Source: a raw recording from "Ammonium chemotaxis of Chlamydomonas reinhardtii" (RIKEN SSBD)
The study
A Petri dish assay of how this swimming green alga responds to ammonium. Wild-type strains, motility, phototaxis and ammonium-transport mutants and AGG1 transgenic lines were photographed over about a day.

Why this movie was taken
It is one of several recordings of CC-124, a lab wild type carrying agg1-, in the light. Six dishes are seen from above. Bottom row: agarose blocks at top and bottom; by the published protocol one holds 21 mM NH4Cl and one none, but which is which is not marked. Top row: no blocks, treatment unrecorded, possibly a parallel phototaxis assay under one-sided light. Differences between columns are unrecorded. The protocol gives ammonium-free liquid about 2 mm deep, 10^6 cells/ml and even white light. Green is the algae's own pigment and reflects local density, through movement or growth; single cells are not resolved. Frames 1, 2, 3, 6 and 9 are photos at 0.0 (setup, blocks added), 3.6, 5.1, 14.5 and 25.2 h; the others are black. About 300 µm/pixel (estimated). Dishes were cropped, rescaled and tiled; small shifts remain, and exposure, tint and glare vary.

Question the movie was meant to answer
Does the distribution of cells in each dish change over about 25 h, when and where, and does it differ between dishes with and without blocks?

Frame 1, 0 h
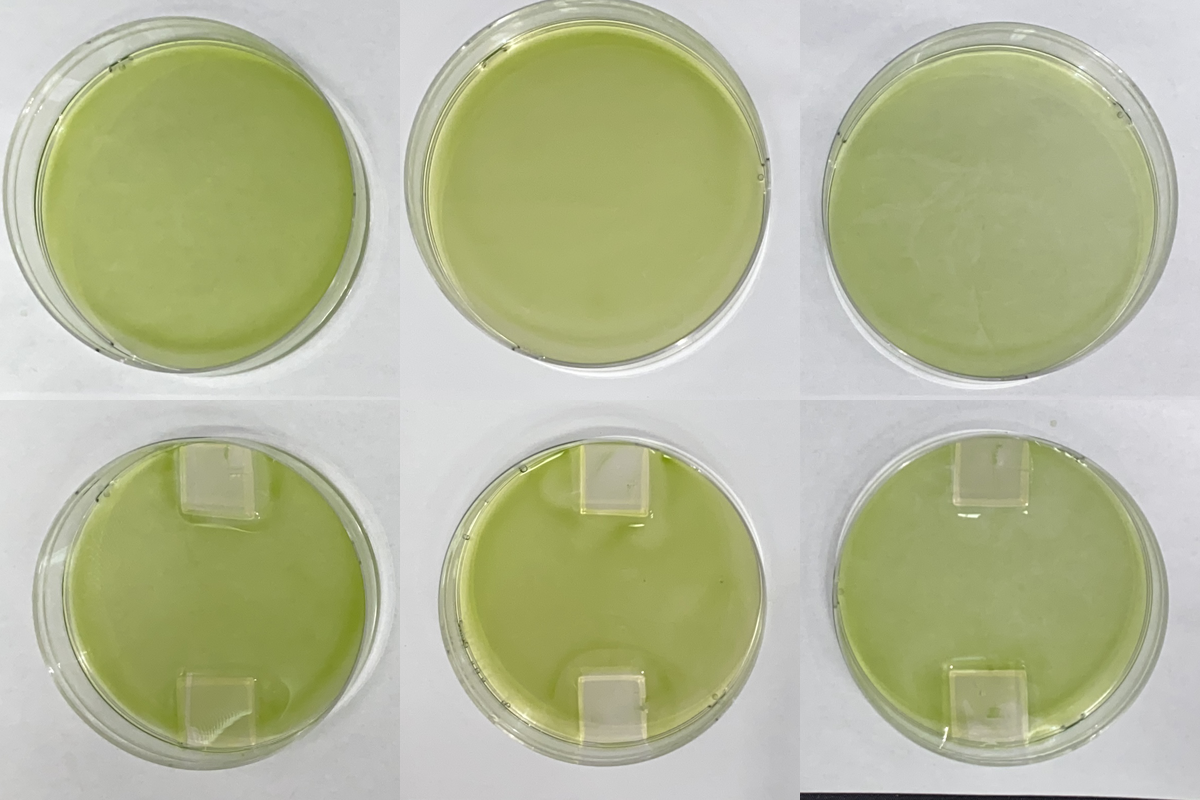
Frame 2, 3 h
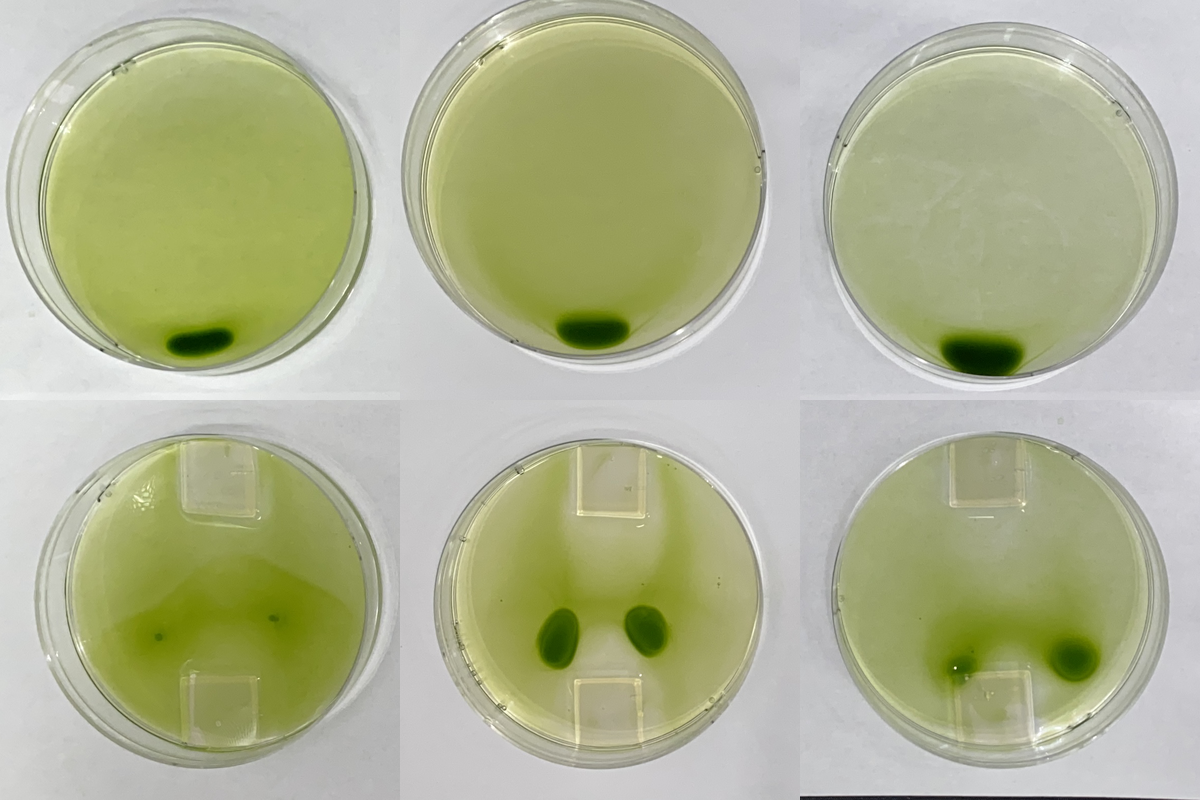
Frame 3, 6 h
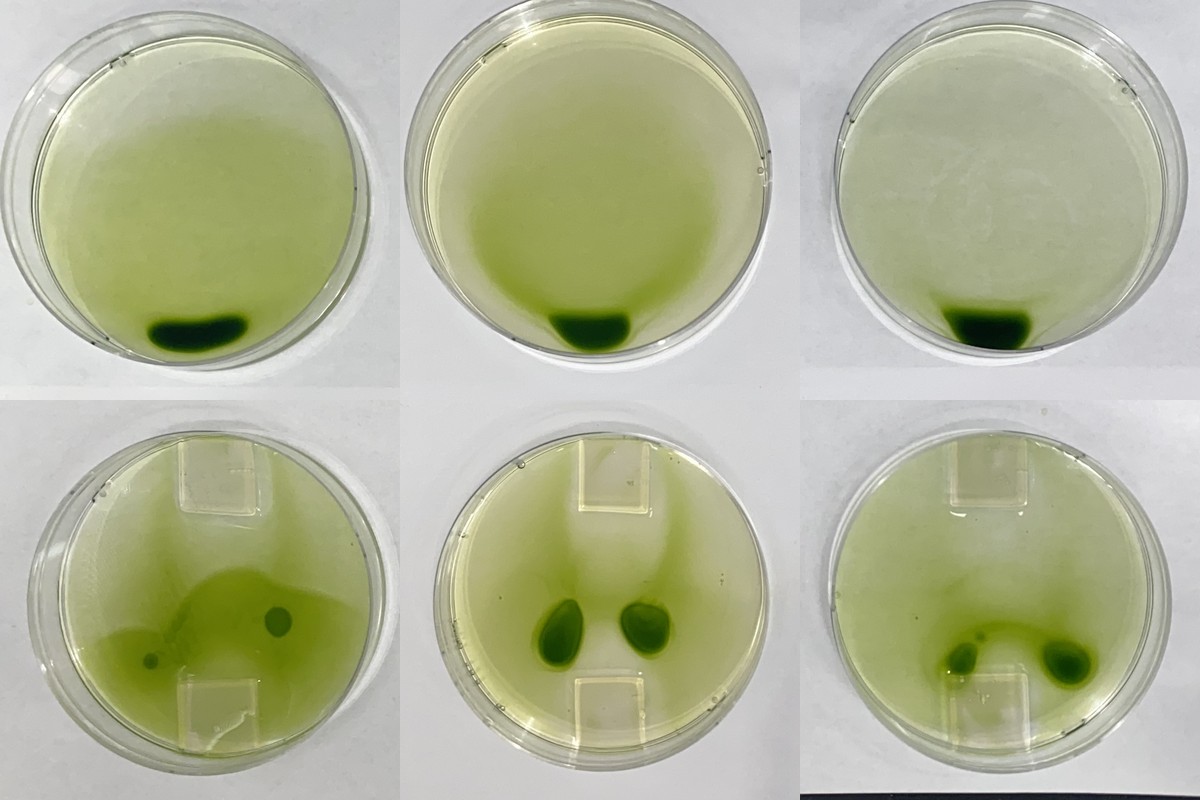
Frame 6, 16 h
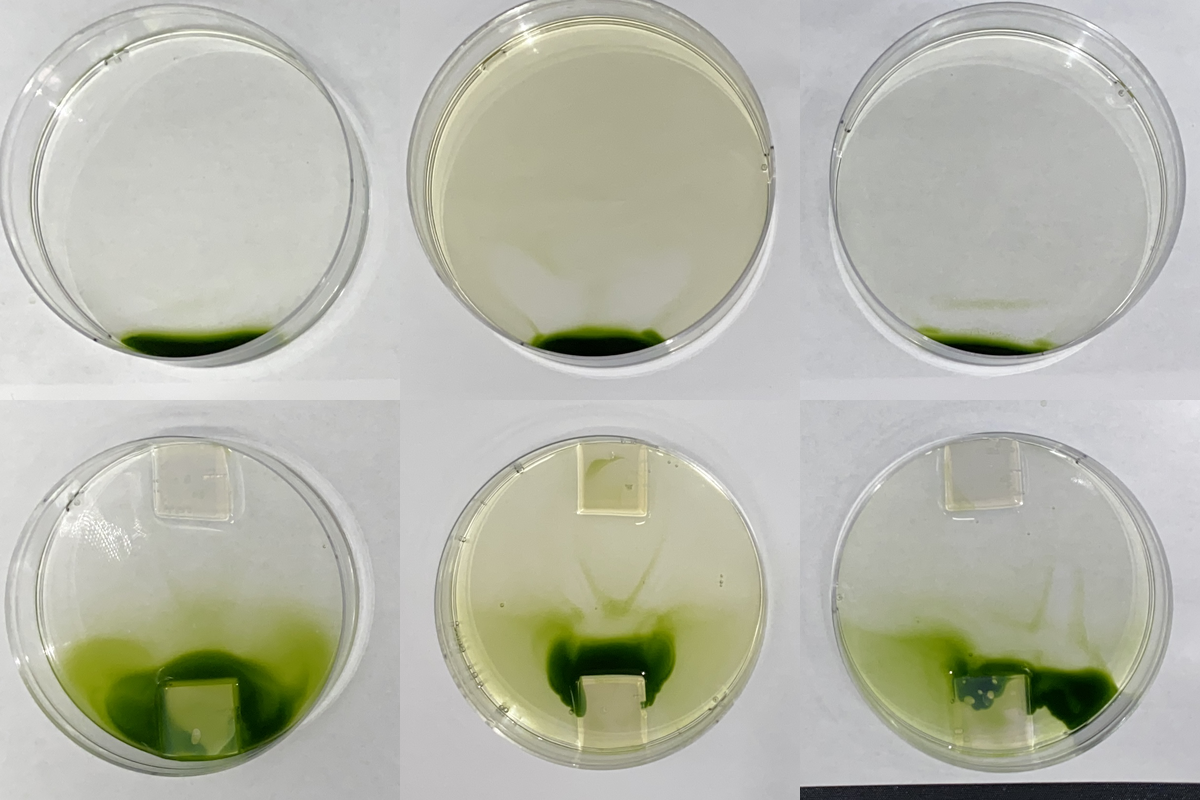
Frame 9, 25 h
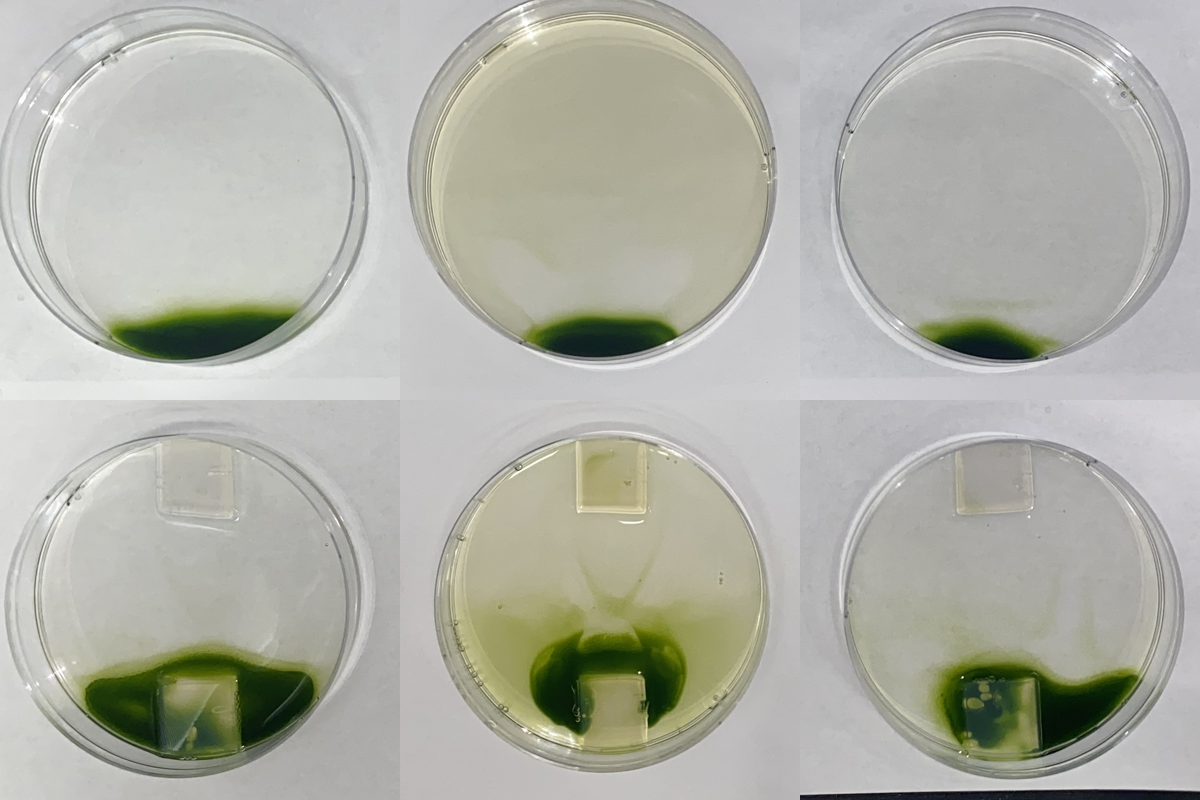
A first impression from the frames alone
Cells gather first in two off-axis clusters, in line with the edges of the upper block. Seen: by 3.6 h cells form paired clusters, or small paired foci in the left dish, on either side of the line joining the blocks. Streams run back past the two sides of the upper block, and in the middle dish a corridor roughly as wide as the block is thinned between them. A single ammonium source should draw one crowd centred on its own axis. The lane geometry suggests that the upper gel splits the cue. It may bend or focus light into two paths for phototactic cells, or divide a near-surface flow. A balance between light and ammonium is the other option. Block-free dishes form only one patch. The optical reading is inference.

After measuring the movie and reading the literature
Swimming algae gather in two side-by-side crowds first
About three hours after two gel blocks were placed in a dish, swimming green algae had collected in crowds to the left and right of the line joining the blocks in all nine dishes measured, and eight of the nine later held one main mass; what splits the early crowd is untested.

The tests that would settle this finding cannot be run here: there is no block-free dish under the same even light, no single or wider block, no light map and no phototaxis mutant. What follows is therefore a pattern with an open cause.

In CC-124 between two agarose blocks, cells do not first form one crowd facing the ammonium. Nothing dense is present at setup; by about 3 h there are dense groups on both sides of the line joining the blocks in 9 of 9 dishes over three dates. The count is 7 to 9 of 9 across four thresholds, and the foci in the main movie's left dish are tiny. By 5-6 h six dishes are still two-sided, and by 12-14.5 h eight have one main mass. The images are single photos, so averaging cannot create this, but the formation itself was not photographed.

The first reader's alignment with the upper block is not supported: clusters miss its edges by up to 46 px, and the pair midpoint does not follow the block being left. Hand-read edges and little variation in block position make that a weak test.

A pale strip does go with the block that cells leave. It is paler than both flanks in 7 of 9 dishes at about 3 h and 0 of 9 at setup. In 9_27, where movement is reversed (source on top, or photos turned), it lies at the lower block. Block-free dishes show it in 0 of 6, but they were probably lit from one side. Against a causal role, two dishes without a clean strip still split, and strip depth does not predict spacing (rho 0.18). I give a block-made split about 40%, and the optical version by the upper gel about 15%.

The main rival is uneven light. The right group is higher in 9 of 9 dishes, 8 of 9 after correcting for block tilt, but neither this nor the column comparison is decisive. Arbitrary self-aggregation is less likely: random pairs would lie this way about 20% of the time, though dishes of one day are not independent.

The nearest paper, PMC10319813, is the source. It reports gathering near the centre before movement, and plots a centre strip only. Its photos may show the pairs; the text I read does not mention them. It reports that eye3-2 and ptx1 still reach ammonium. Whether they form pairs, with a block-free dish in the same light, would be the next test.

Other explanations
1. Uneven box light acting on a light-avoiding strain (about 30%). For: the right group is higher in the picture in 9/9 dishes, 8/9 after correcting for block-axis tilt; the third column is right-heavy on both 9_20 and 9_24 (476/1650, 700/1721 px) though not on 9_27 (544/537). The paper says non-homogeneous light biases cells heavily. Against: column matching between days was not the best permutation (75.7 against 79.9); the paper moved the source and argues for no light bias. The tilt is unchanged by a 180-degree turn, so it cannot separate a room cue from a handed bias.
2. Self-aggregation at arbitrary places (about 15%). For: several blobs in 9_27. Against: random pairs in a disc would straddle the axis and lie within 25 degrees of perpendicular 20% of the time, against 9/9 seen (tilts -2 to 22 degrees); dishes of one day share a culture, so the independent count is nearer three.
3. Flow around blocks (about 10%): untestable in stills hours apart.
4. Artefact of glare, tiling or threshold: rejected (about 5% or less); two-sided at 7-9/9 across four thresholds.

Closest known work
Nearest: PMC10319813 (opened): same strain and assay, probably the same photos; reports gathering near the centre before migration. Left as new: the gathering is left-right split (9/9 dishes), with a pale strip before the block being left (7/9); neither is in the text I read. 
PMC11621555 (opened in part): same group's later ammonium assay in 3 mm lanes, too narrow for pairs of this spacing. 
PMC8759663 (opened in part): bacterial aggregates in soft agar that move and merge; many mm-spaced spots, no blocks. 
PMC5471259 (opened in part): Chlamydomonas accumulates along a local light gradient; millimetre scale or less, positive phototaxis. 
PMC5199022 (opening of abstract only): Euglena flux in light gradients. PMC7619489 (opening of abstract only): lensing by the cell body, not by gel.

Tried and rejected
Alignment with block edges, midpoint following either block, spacing following block width: not supported, weak test. Strip depth predicting spacing: no (rho 0.18, p = 0.64). Strip at the other (presumed source) block: 5-7/9 by box placement, but in several dishes the flanking boxes include the clusters, so this count is not used as evidence. Box-specific positions between days: not established. Tilt as a test of room light: not decisive. Moved-block and mutant movies: only two others are offered (a check refused a list request). Four literature searches found no report of gel blocks splitting an algal crowd.

